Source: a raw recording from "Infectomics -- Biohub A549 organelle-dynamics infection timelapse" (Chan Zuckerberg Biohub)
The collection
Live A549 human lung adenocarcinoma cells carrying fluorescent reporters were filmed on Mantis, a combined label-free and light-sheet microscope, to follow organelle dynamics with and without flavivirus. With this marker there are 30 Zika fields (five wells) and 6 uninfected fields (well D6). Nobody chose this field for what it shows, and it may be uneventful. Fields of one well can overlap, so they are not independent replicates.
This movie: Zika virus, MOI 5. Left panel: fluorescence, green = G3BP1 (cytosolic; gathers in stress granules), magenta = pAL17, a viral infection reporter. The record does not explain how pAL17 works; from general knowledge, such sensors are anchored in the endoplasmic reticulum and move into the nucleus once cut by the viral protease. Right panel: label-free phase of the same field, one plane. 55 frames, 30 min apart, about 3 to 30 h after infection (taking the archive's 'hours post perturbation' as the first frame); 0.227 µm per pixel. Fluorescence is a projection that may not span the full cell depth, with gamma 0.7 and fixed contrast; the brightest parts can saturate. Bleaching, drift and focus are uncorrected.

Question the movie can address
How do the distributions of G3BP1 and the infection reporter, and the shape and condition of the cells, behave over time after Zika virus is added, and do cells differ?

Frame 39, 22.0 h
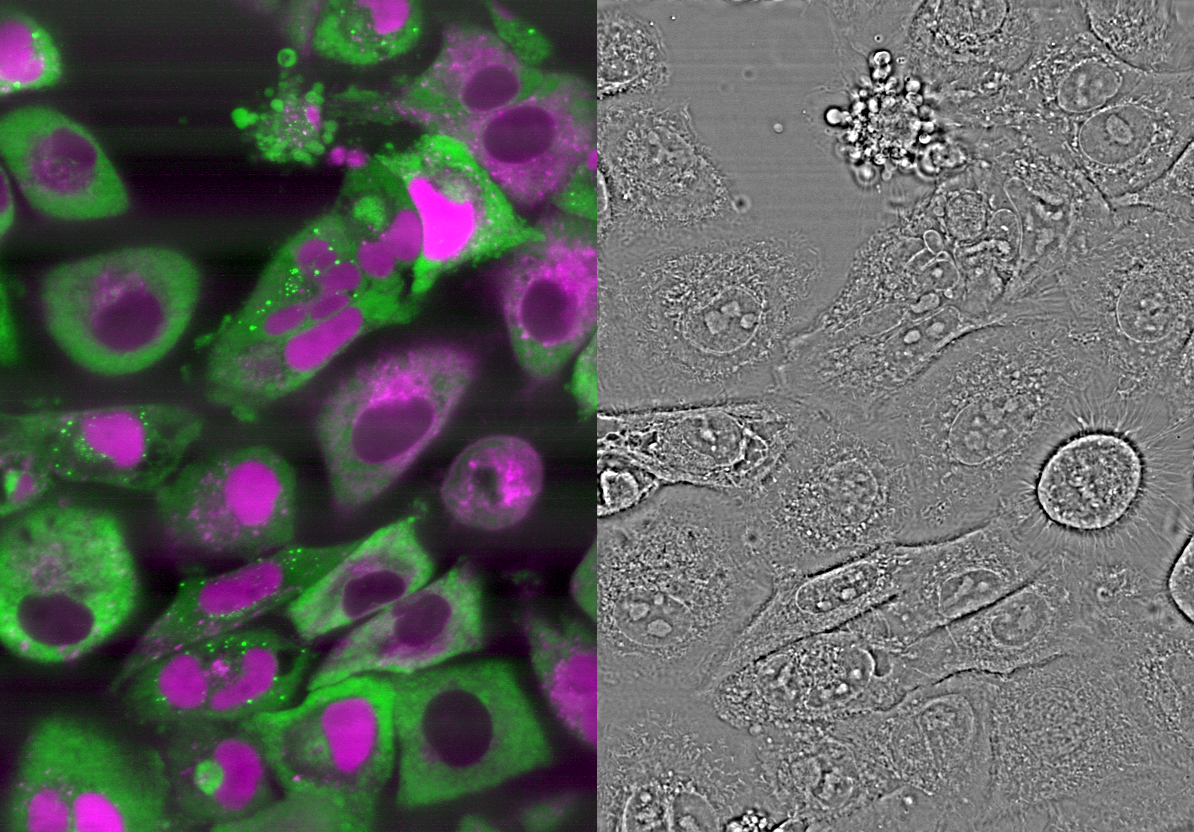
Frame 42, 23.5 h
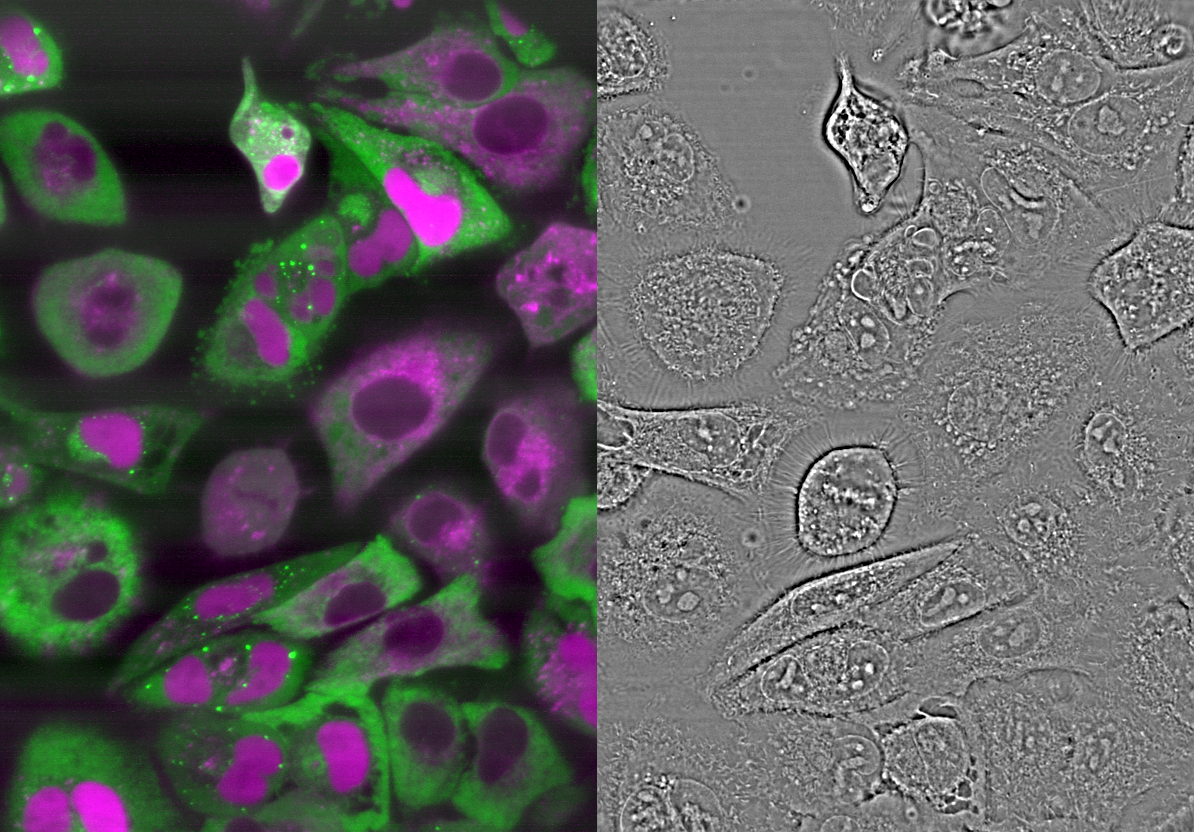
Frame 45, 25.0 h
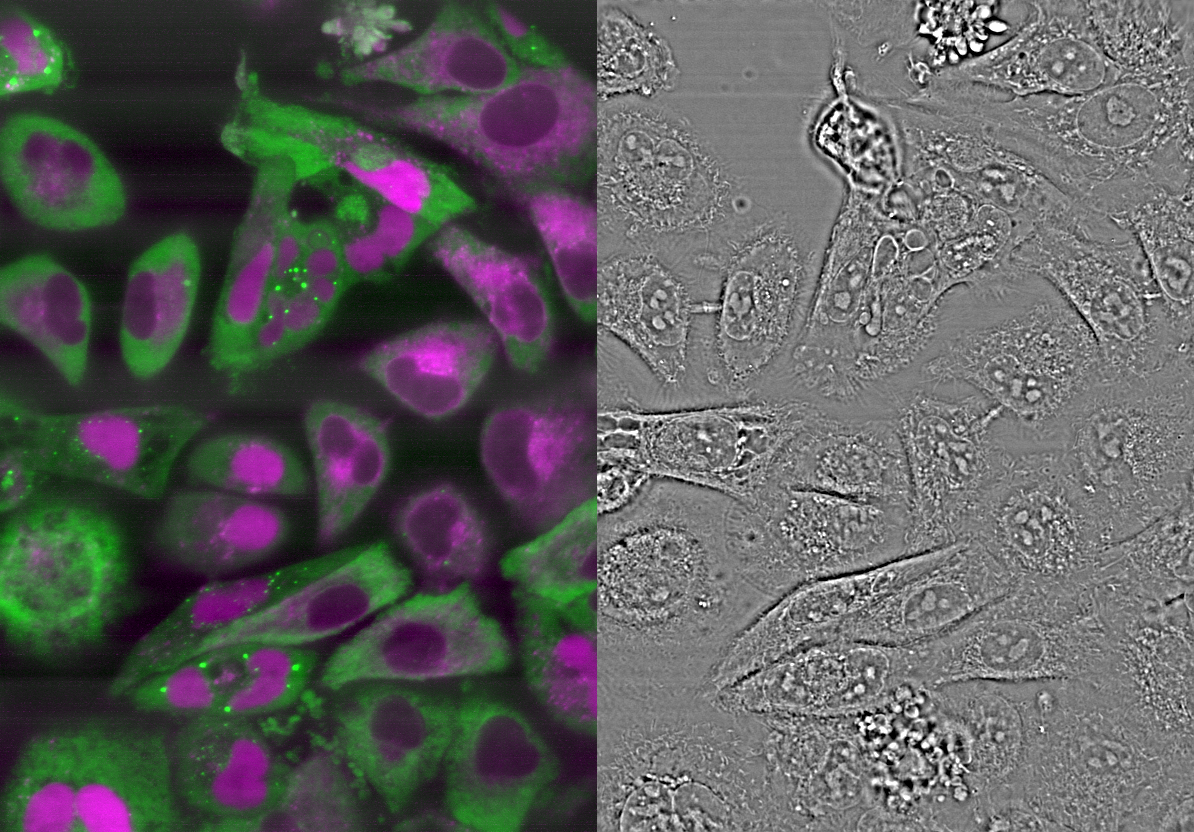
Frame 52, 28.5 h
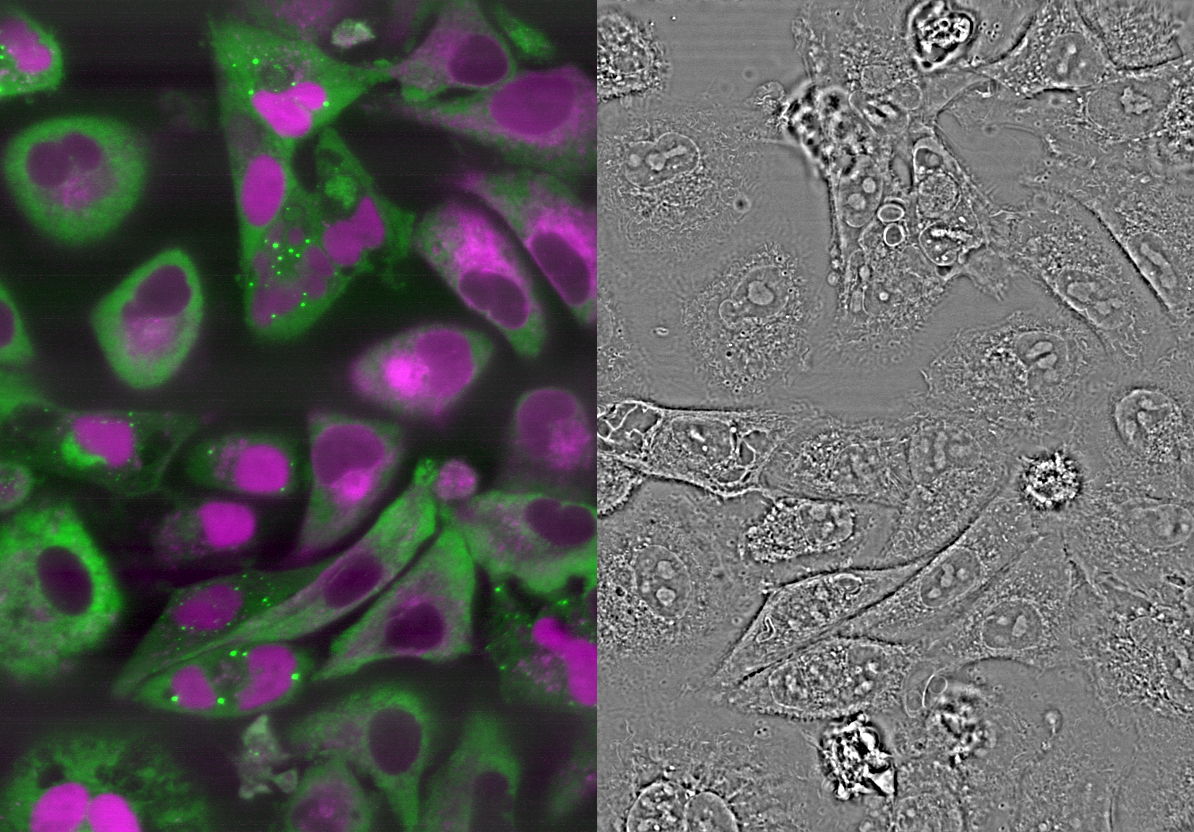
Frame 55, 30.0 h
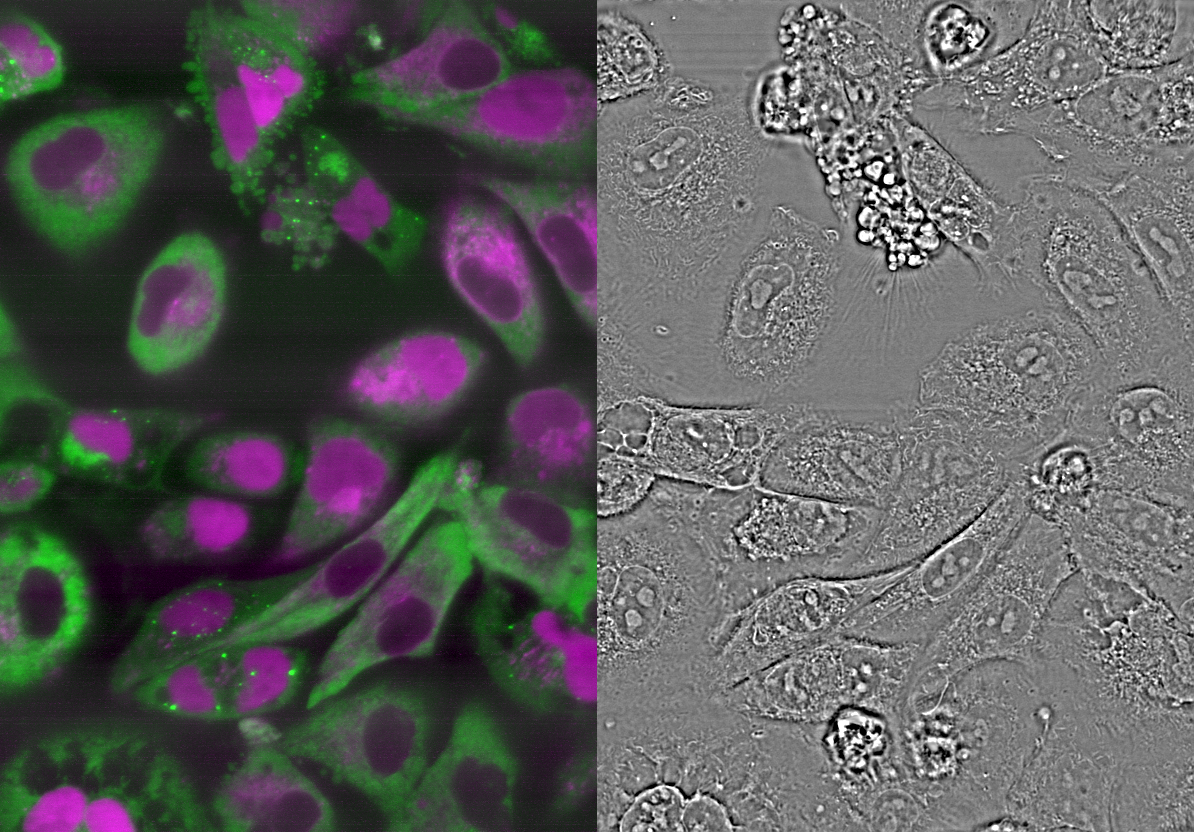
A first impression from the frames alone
Sister cells turn reporter-positive together about 5 h after division. Seen: both daughters have dark nuclei beside dense pAL17 masses after division. Both nuclei brighten toward or past their cytoplasm at 28.5-30 h, while several unrelated reporter-rich neighbours stay dark. My notes called them two central cells and did not treat them as sisters. Known: daughters share the mother's cytoplasm. Inference: if pAL17 is a protease sensor, the mother was probably already infected but below detection, and the time to protease activity was inherited. This would mean a dark nucleus at division is not proof of an uninfected cell. Shared position or similar flattening is the main alternative.

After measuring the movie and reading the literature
Two sister cells turn on infection reporter together
After one cell in a Zika-treated culture divided, both daughters' nuclei filled with the infection reporter about four to six hours later and about an hour apart; across four Zika fields all 13 hand-traced sister pairs shared the same fate, but most simply stayed dark and an unrelated neighbour turned on just as promptly, so inheritance is not proven.

The decisive test, blind tracking of every division in all fields, could not be run, and the timing test I could run went against the strong claim: sisters do not turn on closer together in time than unrelated cells of the same wave.

The event itself is real. A reporter-rich cell in the middle of the field divides at 24.0 h and its two daughters can be followed without a gap to 30 h. The mother's nucleus is dark and its signal flat before mitosis. Both daughters start dark; from about 28 h both nuclei fill, one from about 22 to 51 units and the other from about 18 to 34, while the reporter around them does not fall in step. The delay is 4 to 6 h. Images are projections, so reporter lying over a nucleus may add to early values, but the late fill is uniform and neighbours in the same frames stay flat.

Is kinship the reason? A neighbouring mother divides within the same hour and both her daughters stay dark, so division or location alone is not enough. But an unrelated neighbour begins to fill at about the same time.

Across four Zika fields, 13 of 13 hand-traced sister pairs share the same fate: four both on, nine both dark. Random re-pairing within movies gives such agreement with probability 0.007, or 0.03 without two pairs whose nuclei were already raised when first seen. Sisters also change by more similar amounts than non-sisters at the same distance (0.12 vs 0.40 log2; p about 0.005). This leans on one field, C6: without it p is 0.10, and in field C5 sisters are no more alike than re-paired cells. Only one other pair, in C6, clearly repeats the pattern of a dark division followed by two turn-ons, dark for about 15 h first. In the uninfected field, cells divide and none was seen to turn on, but I did not track sisters there.

So what is seen is shared fate in a small, non-blind sample. What is untested is the cause. Inherited virus, inherited permissiveness, inherited reporter level and shared surroundings would all fit; absolute reporter level is strongly shared by sisters. Nothing here measures virus in the mother, so the claim that a dark nucleus at division is not proof of an uninfected cell stays plausible but unproven.

The record has no paper. The nearest paper opened, PMC9640912, shows the same kind of reporter entering nuclei in dengue-infected cells; the passages read do not compare sisters. What is left as new is only the sister comparison, a suggestive case rather than a finding.

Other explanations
1. Shared neighbourhood or shared wave of infection (progeny virus, signals from nearby dying cells). FOR: C1, non-sister 27 µm from B1, rises at about the same time; same-wave non-sisters are as synchronous as sisters. AGAINST: D1, 18 µm from B1, stays dark; among non-sisters distance does not predict fold difference (r = -0.10). About 30%.
2. Shared reporter level rather than infection timing. FOR: absolute nuclear levels are strongly sister-alike (0.24 vs 0.83 log2), and a brighter cell is detected sooner. AGAINST: some likeness remains after normalising to own baseline. A contributor, about 5% alone.
3. Chance (two of three late turn-ons being sisters). With 2 of 8 paired cells on in this field, they would be sisters 1 time in 7 by chance; main alone p = 0.08. About 10%.
4. Mitosis itself moving reporter into nuclei. AGAINST: 9 of 13 pairs divide and stay dark. About 3%.
5. Projection, focus or optics. AGAINST: flat neighbours in the same frames. About 2%.

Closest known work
Nearest opened: PMC9640912 (keyword passages): ER-anchored protease reporter moving to the nucleus in dengue-infected U2OS cells from about 8 h (23 infected cells), none in mock. Same: reporter principle and single-cell timing. Differs: dengue, U2OS, no sister comparison in the passages read. What is left as new is only the sister comparison.
PMC12336820 (keyword passages): same kind of reporter, translocation at about 12 h, cleavage-motif dependent; no lineage analysis in the passages read.
PMC5671993 (keyword passages): HSV-1 onset varies between cells and narrows at high MOI; no sister comparison in the passages read.
PMC6039982 (abstract only): pedigree correlations in A549 cells given a toxin; no virus.
PMC9708068 (abstract only): sisters symmetric in proliferation in organoids; no virus.

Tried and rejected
The required test (all divisions, blind, 30 Zika and 6 control fields, raw intensities) could not be run; only 5 other movies could be opened. Run instead: 13 hand-traced pairs, permutation, leave-out and onset gaps under several thresholds; the onset-gap test came out against inherited timing. An apparent discordant pair at upper right (one bright, one dark at frames 51-55) was not counted: no rounding is seen and the second nucleus is already at the field edge in frame 32; if it were a real pair, the tally would be 13 of 14. Cell A, already positive, divides with both daughters positive: not informative on onset. A positive cell divided at about frame 20 and its halves rejoined as a binucleate cell by frame 24: not used. Ring N/C was dropped for the statistics because contours leaked in some frames. H2 after frame 49, Q2b frames 48-52 and P3b before frame 15 were dropped as off-nucleus. B5 was not traced.

